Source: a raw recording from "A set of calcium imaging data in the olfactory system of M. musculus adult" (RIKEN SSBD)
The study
In vivo two-photon GCaMP imaging (Olympus FV1000) of sensory neuron cell bodies, their axon terminals in glomeruli, and mitral/tufted cell dendrites and cell bodies. The collection compares activity during nasal airflow (natural breathing, artificial sniffing or continuous flow) and during odors at several dilutions.

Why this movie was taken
It is one trial of many, not chosen for what it shows. It films olfactory bulb glomeruli in a living adult mouse (mitral/tufted cell dendrites, inferred; GCaMP variant not recorded). Odor: benzaldehyde 1:2000, inferred from the file label 'bz2000'. Artificial sniffing, about one cycle per 0.6 s (inferred). Stimulus times are not recorded; onset near 43 s is inferred from other trials in the series, and the offset is unknown. Both panels show the same 505 x 24 µm strip, 0.66 µm per pixel. Top: gray fluorescence, lightly smoothed. Bottom: dF/F against the mean of 36-41 s, 4 µm blur: black no change, red +30%, yellow +80%, white +150% or more, blue -25%, cyan -50%. 253 frames, each the mean of 3 scans, 0.111 s apart, from 36.0 to 63.9 s of a 70 s recording. Detector offset was not subtracted, and there is no motion or bleaching correction. Individual glomeruli are not labelled.

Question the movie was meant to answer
Does fluorescence along the strip change around the inferred odor time, and if so where, when, in which direction and for how long, and does it follow the sniff cycle?

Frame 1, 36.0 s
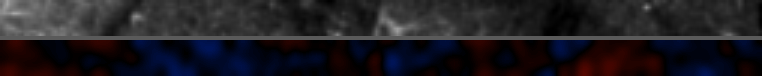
This strip probably crosses several glomeruli of the mouse olfactory bulb, where the apical dendritic tufts of mitral and tufted cells meet olfactory sensory axons. Each glomerulus collects axons from sensory neurons expressing one odorant receptor type. Their glutamate, supplemented by external tufted cells, depolarizes the tufts; calcium enters through voltage-gated channels and NMDA receptors, and GCaMP brightens. Periglomerular and short-axon cells restrain this drive, and granule cells inhibit the same neurons deeper down, so an odor can push a glomerulus above or below its resting level. In other work, airflow alone also excites many sensory neurons mechanically, so artificial sniffing can pace the bulb without odor. Benzaldehyde will test which tufts add an odor response to that rhythm.

The dendrites now appear to be at rest, about 7 s before the inferred odor onset. Finely textured neuropil with a few brighter processes is interrupted by dark gaps, which may be glomerular borders or blood vessels. Calcium signal departs only weakly from the baseline mean, slightly up in some stretches and down in others, with no strongly active glomerulus. These patches could reflect sniff phase, spontaneous activity, photon noise or slight brain movement; one frame cannot separate them.

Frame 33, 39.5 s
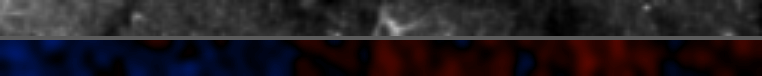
The tufts are resting but not silent: several regions already follow the artificial sniff before any odor. GCaMP signal in the brighter neuropil at one end of the strip, around the bright branched process and in a stretch nearer the other end swings about 4% above and below its mean once per 0.6 s. The end neuropil peaks roughly 0.2 s after the branched-process tufts, so one region is high while the other is low. The tufts just across the dark gap and at the far end barely follow.

Airflow is the likely pacemaker. In other work, moving air alone locks sensory neurons to the sniff, partly through mechanosensation (PMC7378796), and about half of glomeruli respond to airflow (PMC13116878). Different receptors, mucosal positions or local inhibition could give each glomerulus its own delay.

Brain movement paced by the sniff is less likely, because the regions differ in phase, some hardly oscillate, and the processes keep their positions to within about a micrometre. These small swings set the level a benzaldehyde response must exceed.

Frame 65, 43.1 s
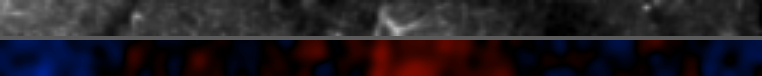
The tufts have reached the inferred odor time with only their sniff-paced resting activity. Around the bright branched process and at the opposite end, GCaMP signal keeps swinging by about 4-5% at roughly 0.6 s intervals, though less regularly than before. The end neuropil still peaks about 0.2 s after the branched-process tufts, so the two regions probably share one pacemaker, the nasal airflow, and differ in delay.

The branched-process tufts are up again at 43.1 s, by about 7% across roughly 100 µm, compatible with one glomerulus. This matches their earlier sniff peaks in size, so it is more likely another sniff than the start of a benzaldehyde response.

One small process near the other end brightened by nearly 30% at 41.3 s and was back to baseline by about 42.2 s, after a weaker rise near 39 s. Having lasted more than a second, it spans more than one sniff; it may be a slow dendritic calcium transient or a slight focus shift.

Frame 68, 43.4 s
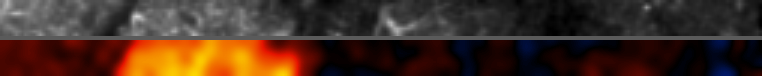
The tufts of one glomerulus, or of two tightly packed ones, have just fired together, the first clear response, close to the inferred benzaldehyde onset. The neuropil between the dark gap and the dimmer central zone was at baseline at 43.3 s; by 43.4 s GCaMP signal is up roughly 50-65% across about 110 µm, with sharp borders. Brain movement is an unlikely cause, because the processes hold their positions and neighbouring tissue barely changes.

A jump this synchronous suggests a shared volley from sensory axons carrying one receptor type, probably arriving with an inhalation. In a separate trial of this field, an increase in airflow left this glomerulus unexcited, so benzaldehyde is the likelier cause here. In other work, external tufted cells, glutamate spillover and gap junctions help a glomerulus's tufts activate together, which would explain the near-simultaneous rise.

The tufts around the bright branched process have returned to about their mean, as expected if their rise just before was another sniff-paced swing. Beyond the dark gap, the end neuropil is up about 9%, near the top of its resting range.

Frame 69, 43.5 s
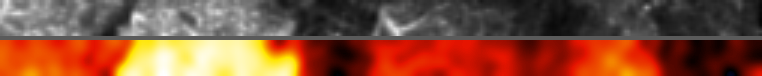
Tufts in at least three more regions have joined the first glomerulus about 0.1 s later, so the response is now staggered across the strip. The early glomerulus has climbed from roughly 50-65% to about 110-130% above baseline. Beyond the dark gap, the end neuropil is up about 40-45%, the tufts around the bright branched process about 30%, and a stretch of about 60 µm nearer the other end about 30-50%. The dim central zone and the far end change little, which argues against light spreading from the first glomerulus or a uniform brightness shift.

Benzaldehyde probably activates several receptor types within the same inhalation. In other work, glutamate release onto mitral and tufted dendrites starts at different latencies after an inhalation in different glomeruli (PMC8059884), which could explain the lag; local inhibition could also delay the others. Relative amplitudes remain uncertain because the unsubtracted offset distorts dF/F most in dim tissue. The slight rise in the end neuropil at 43.4 s may have been the foot of this response.

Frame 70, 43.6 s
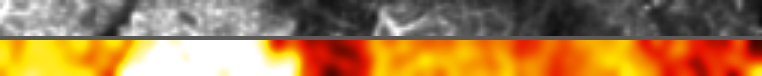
The response has spread to nearly the whole strip within about 0.2 s, less than one sniff cycle. The tufts at the far end, near baseline at 43.5 s, are now up about 30-40%. The regions that joined at 43.5 s keep climbing: the neuropil beyond the dark gap to about 80%, the stretch nearer the other end to about 70%, and the tufts around the bright branched process to about 60-65%. The first glomerulus has reached about 150%, the display limit, so its peak cannot be read.

Benzaldehyde at this dilution is probably recruiting many receptor types, with weaker or slower inputs arriving later in the same inhalation. GCaMP also lags calcium, so part of the continuing climb may reflect spikes already fired. The dim central zone rises only patchily, to about 15-30%, despite bordering the strongest glomerulus, so scattered light cannot explain the spread, though it may contribute there.

A stronger sniff could explain only part of this. In a separate trial, increased airflow strongly excited the branched-process tufts and the stretch, the end neuropil briefly, and the first glomerulus and far end hardly at all. Those last two are therefore the best candidates for a true odor response.

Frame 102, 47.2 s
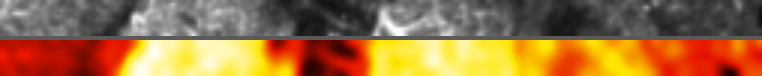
The recruited glomeruli now pulse with the artificial sniff while parting ways in strength. Each responding region rises and falls once per 0.6 s, by roughly 20-30% from trough to peak. Their order within the cycle is stable: the first glomerulus peaks earliest, the branched-process tufts and the stretch nearer the far end 0.10-0.15 s later, and the end neuropil and far end about 0.25 s after the branched-process tufts.

The opening sniffs are the strongest for most. The far end reaches about 120% and the end neuropil about 110% at 44.0 s; the branched-process tufts peak near 125% and the stretch near 100% at 44.3 s. Over 45-47 s they average about 45%, 40%, 90% and 70%. The first glomerulus keeps touching the display limit until about 46 s.

Each inhalation probably delivers a fresh volley of sensory input, so benzaldehyde is still arriving. Different phases point to different input timing or inhibition, and make movement of the whole tissue unlikely. The unequal sag could reflect receptor adaptation, presynaptic inhibition of sensory terminals, or periglomerular and short-axon inhibition; in other work glutamate input itself adapts or grows over successive inhalations (PMC8059884).

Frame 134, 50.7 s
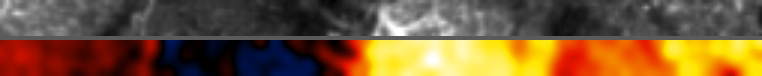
The earliest and strongest glomerulus switches off sniff by sniff while its neighbours stay active. Its tufts step down from about 110% through about 35% at 49.0 s to baseline by 50.5 s, and each sniff adds less: the swing shrinks from about 35% to a few percent by 49.5 s. A process along the dark gap is the last part still raised, by about 20%.

The others keep following the sniff. The branched-process tufts swing between about 80% and 120%, the stretch nearer the far end averages about 50%, and the end neuropil eases from about 30% to 20%. The far end climbs again, its average over the cycle rising from about 45% to 75%.

Because the neighbours still pulse, neither odor offset nor a halt in sniffing explains the loss; drive to this glomerulus is being withdrawn over about eight sniffs. Strongly stimulated sensory neurons may adapt or enter depolarization block; in other work, higher odor concentrations turn sustained glutamate input into strongly adapting input in some glomeruli (PMC8059884). Growing periglomerular or granule-cell inhibition is an alternative. The far end's second rise may reflect release from lateral inhibition or slowly building input.

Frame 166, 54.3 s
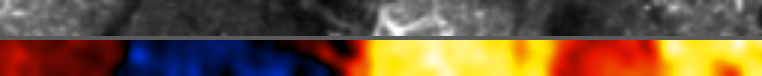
The first and strongest responder settles into sustained suppression while its neighbours stay excited. Its tufts cross below baseline across nearly the whole glomerulus by 51.3 s, then level off about 8% under it through 54.3 s, with almost no sniff rhythm left. The process along the dark gap is the last part to switch off, fading into the suppressed tissue by 51.9 s. Sharp borders and a plateau argue against bleaching or general movement.

Resting calcium probably includes spontaneous and airflow-driven input. Inhibition could remove it: in a separate trial, increased airflow lowered this glomerulus by about 9% without exciting it, while its neighbours were active, and it then recovered. Adapted or blocked sensory neurons could do the same, and in other work suppressed mitral and tufted calcium usually comes with reduced glutamate input (PMC8059884).

Everywhere else the tufts still pulse once per sniff: between about 93% and 121% around the branched process, 24% and 52% in the stretch beside the far end, and 2% and 26% beyond the dark gap. The far end keeps building, from a cycle average of about 85% to 93%. Odor drive is therefore still arriving.

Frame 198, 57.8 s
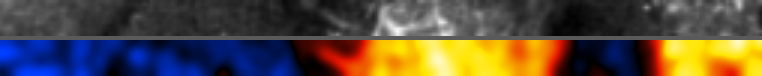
The sniff-paced drive stops in every glomerulus that still had it, within about one cycle near 55.4 s. The branched-process tufts and the stretch beside the far end make their last regular peak at 55.1 s, and the end neuropil and far end at 55.4 s, keeping their usual lag.

What follows differs. The neuropil beyond the dark gap falls from about 20% to 14% below rest by 56.2 s and then lies flat about 17% below, without its resting sniff rhythm. The stretch decays from about 45% to 6% by 56.0 s and its core then dips just below baseline. The branched-process tufts step from an average near 100% to 75-85%, and the far end reaches about 109% at 55.8 s before easing to about 80%; both now waver irregularly.

The shared timing makes stimulus offset the simplest explanation, about 12 s or 20 sniffs after onset; responses in a separate airflow trial ended at a similar time. Activity that outlasts it without a sniff rhythm is probably after-activity, from lingering odor, slowly recovering sensory neurons or circuit persistence. The flat suppression suggests that axons or tufts beyond the gap no longer respond even to airflow, or are inhibited. Suppression is thus not confined to the strongest responder.

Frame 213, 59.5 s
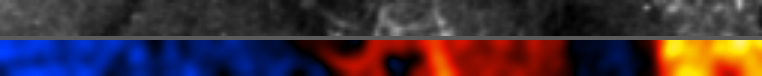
The tufts around the bright branched process now lose the after-activity they kept when the sniff rhythm stopped, leaving only the far end strongly active. GCaMP signal eases from about 80% to 67% by 58.4 s, pauses near 70% at 58.5-58.6 s, then falls to about 54% at 58.9 s and 20% at 59.5 s. The later steps fit passive clearance of calcium and GCaMP decay once entry has largely stopped. The processes keep their positions, so movement is unlikely.

The decline is uneven: one thick process remains near 40-50%, while a small patch beside it dips just below baseline. These dendrites may belong to different mitral or tufted cells, or clear calcium at different rates.

The pause is probably not a sniff response. It comes about 1.1 s after the previous small crest, not one per 0.6 s cycle. A collapse this late, more than 2 s after the pulsing ended, suggests that lingering input or circuit persistence has run out, or that inhibition has cut it short. The far end eases more slowly, from about 80% to 65%, so the after-activity ends locally. The regions already suppressed stay below rest.

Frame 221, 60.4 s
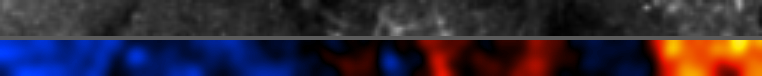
The tufts around the bright branched process finish switching off. Their neuropil falls smoothly from about 20% to within about 10% of baseline, more than halving over 0.9 s. This supports passive calcium clearance and GCaMP decay after drive has largely stopped. No rebound appears in a period longer than the sniff cycle, so any remaining sniff-driven input is too weak to see here.

The decay leaves individual dendrites distinguishable. The thick process drops by about half but stays the brightest, and a second process nearer the far end stays near 15-20%; thicker dendrites may clear calcium more slowly or still receive input. The small patch beside the branch deepens to about 15% below rest, so suppression is probably local to some dendrites, although a slight focus change could contribute.

The far end eases from about 65% to 50%, mostly after 60.2 s, continuing the slow run-down of its after-activity. The suppressed regions hold their levels.

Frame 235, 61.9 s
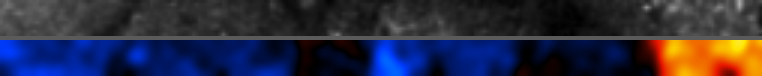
The tufts around the bright branched process pass through their resting level into suppression. The small patch by the branch leads, spreading and deepening from about 15% to 25-30% below baseline by 61.1-61.4 s, then levelling off. Nearby neuropil follows to about 10% below, and the thick process goes last, reaching baseline or slightly under by 61.9 s. The dim central zone stays near baseline.

Passive decay alone would stop at the old resting level, so the calcium entry that sustained rest has probably fallen too. The stretch beside the far end again shows a faint 0.6 s rhythm in its resting phase, so air is probably still moving; the branched-process tufts have largely lost theirs, through inhibition or unresponsive sensory axons. In a separate trial the same tufts ended about 13% below rest after strong airflow, so this after-suppression does not require benzaldehyde. The thick process's late but complete fall favours slow clearance over continuing input. A small focus change could exaggerate the patch.

The far end dips to about 40% at 60.6 s, then recovers to about 50-55%. Its after-activity persists in slow, irregular waves, with no clear sniff rhythm.

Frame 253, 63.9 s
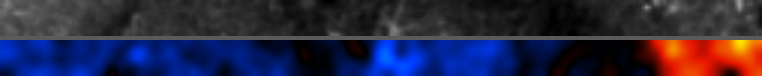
Only the far-end tufts remain excited, and their activity is weakening unevenly. GCaMP signal falls from about 55% to 32% by 62.6 s, returns to about 52% at 63.3 s, then drops to about 36% by 63.9 s. The brief recovery argues against purely passive decay: calcium entry probably still arrives in bouts, about 20 s after the inferred onset. The highs are about 1.3 s apart, not one per 0.6 s cycle, and no sniff rhythm is detectable here although the neighbouring stretch keeps a faint one; slight axial movement could contribute. A small spot inside this region stays near baseline, perhaps a non-responding process or a vessel.

The suppressed tufts show almost no recovery. The first glomerulus has now stayed below rest for more than 12 s, and neuropil beside the bright branch deepens slightly, to about 15% below. Such durations far outlast a single sniff, suggesting sustained inhibition or lost axonal drive.

Since the sniff-paced drive ended near 55.4 s, the far end is probably showing after-activity rather than answering fresh benzaldehyde. Lingering odor in the nose cannot be excluded.

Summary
In a glomerulus, sensory axons carrying one receptor type excite mitral and tufted dendrites, while local interneurons restrain them. The dendrites, presumed to carry the GCaMP here, show only weak, partly sniff-paced swings of about 4-5% until 43.3 s. At 43.4 s the tufts of one glomerulus, or two packed together, fire as a unit, up 50-65% over about 110 µm. Within 0.2 s nearly the whole strip follows, the dim central zone only weakly, so benzaldehyde probably drives many receptor types in one inhalation.

The regions then pulse with every sniff at their own phase and part ways in strength. The earliest, strongest responder touches +150% until about 46 s, then fades sniff by sniff and is below rest by 51.3 s. Near 55.4 s the rhythm stops everywhere else, probably at odor offset. The neuropil beyond the dark gap drops below rest by 56.0 s and the stretch beside the far end returns to baseline. The branched-process tufts keep 75-85% until about 58 s, then decay into suppression by 61.9 s. At 63.9 s only the far end remains excited. Changing axonal drive and local inhibition probably both shape these courses.

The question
Yes. Nearly all regions rise between 43.4 and 43.6 s. Excitation lasts about 7 s in the first glomerulus, 12 s beyond the dark gap, 13 s in the stretch beside the far end, 17 s around the branched process and over 20 s at the far end, outlasting the movie. Direction reverses with time: levels of about 10-17% below rest follow in the first glomerulus, beyond the gap and around the branched process.

It follows the sniff cycle. From onset to 55.4 s the responding regions rise and fall once per 0.6 s, the first glomerulus only until it fades near 50 s. Within each cycle the first glomerulus peaks earliest, the branched-process tufts and stretch 0.10-0.15 s later, and the end neuropil and far end about 0.25 s after the branched-process tufts. The end, branched-process and stretch regions follow weakly even before odor.

In one trial of the same field with increased airflow, the branched-process tufts and stretch responded strongly, the end neuropil briefly, and the first glomerulus and far end hardly at all. The last two are therefore the clearest odor responses; elsewhere airflow may contribute. Stimulus times remain inferred, and slow axial drift could add slightly to the late decreases.

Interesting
1. The earliest and strongest responder is the first to fall below rest, while odor still drives its neighbours. Its sensory neurons may adapt or enter depolarization block, or inhibition may build. The same glomerulus dipped about 9% during increased airflow without being excited, so inhibition is plausible; the cause stays uncertain. Imaging axon terminals and dendrites together across dilutions, with and without GABA receptor blockers, would separate these.

2. The far end sags after its first peak, climbs from a cycle average of about 45% to 75% as the first glomerulus switches off, and stays active more than 8 s after the sniff rhythm stops. The climb could be release from lateral inhibition, but slowly building input fits equally; the after-activity could be lingering odor or circuit persistence. Confidence in the cause is low. Silencing the first glomerulus optogenetically during odor, and measuring odor clearance from the nose, would test them.

3. Dendrites around the bright branched process switch off unevenly: at 59.5 s a thick process is near 40-50% while a patch beside it is below baseline. Sister cells may receive different inhibition, or thick dendrites may clear calcium slowly. Confidence is moderate, since a focus shift could exaggerate it. Sparse labelling with volumetric imaging over repeated trials would tell.

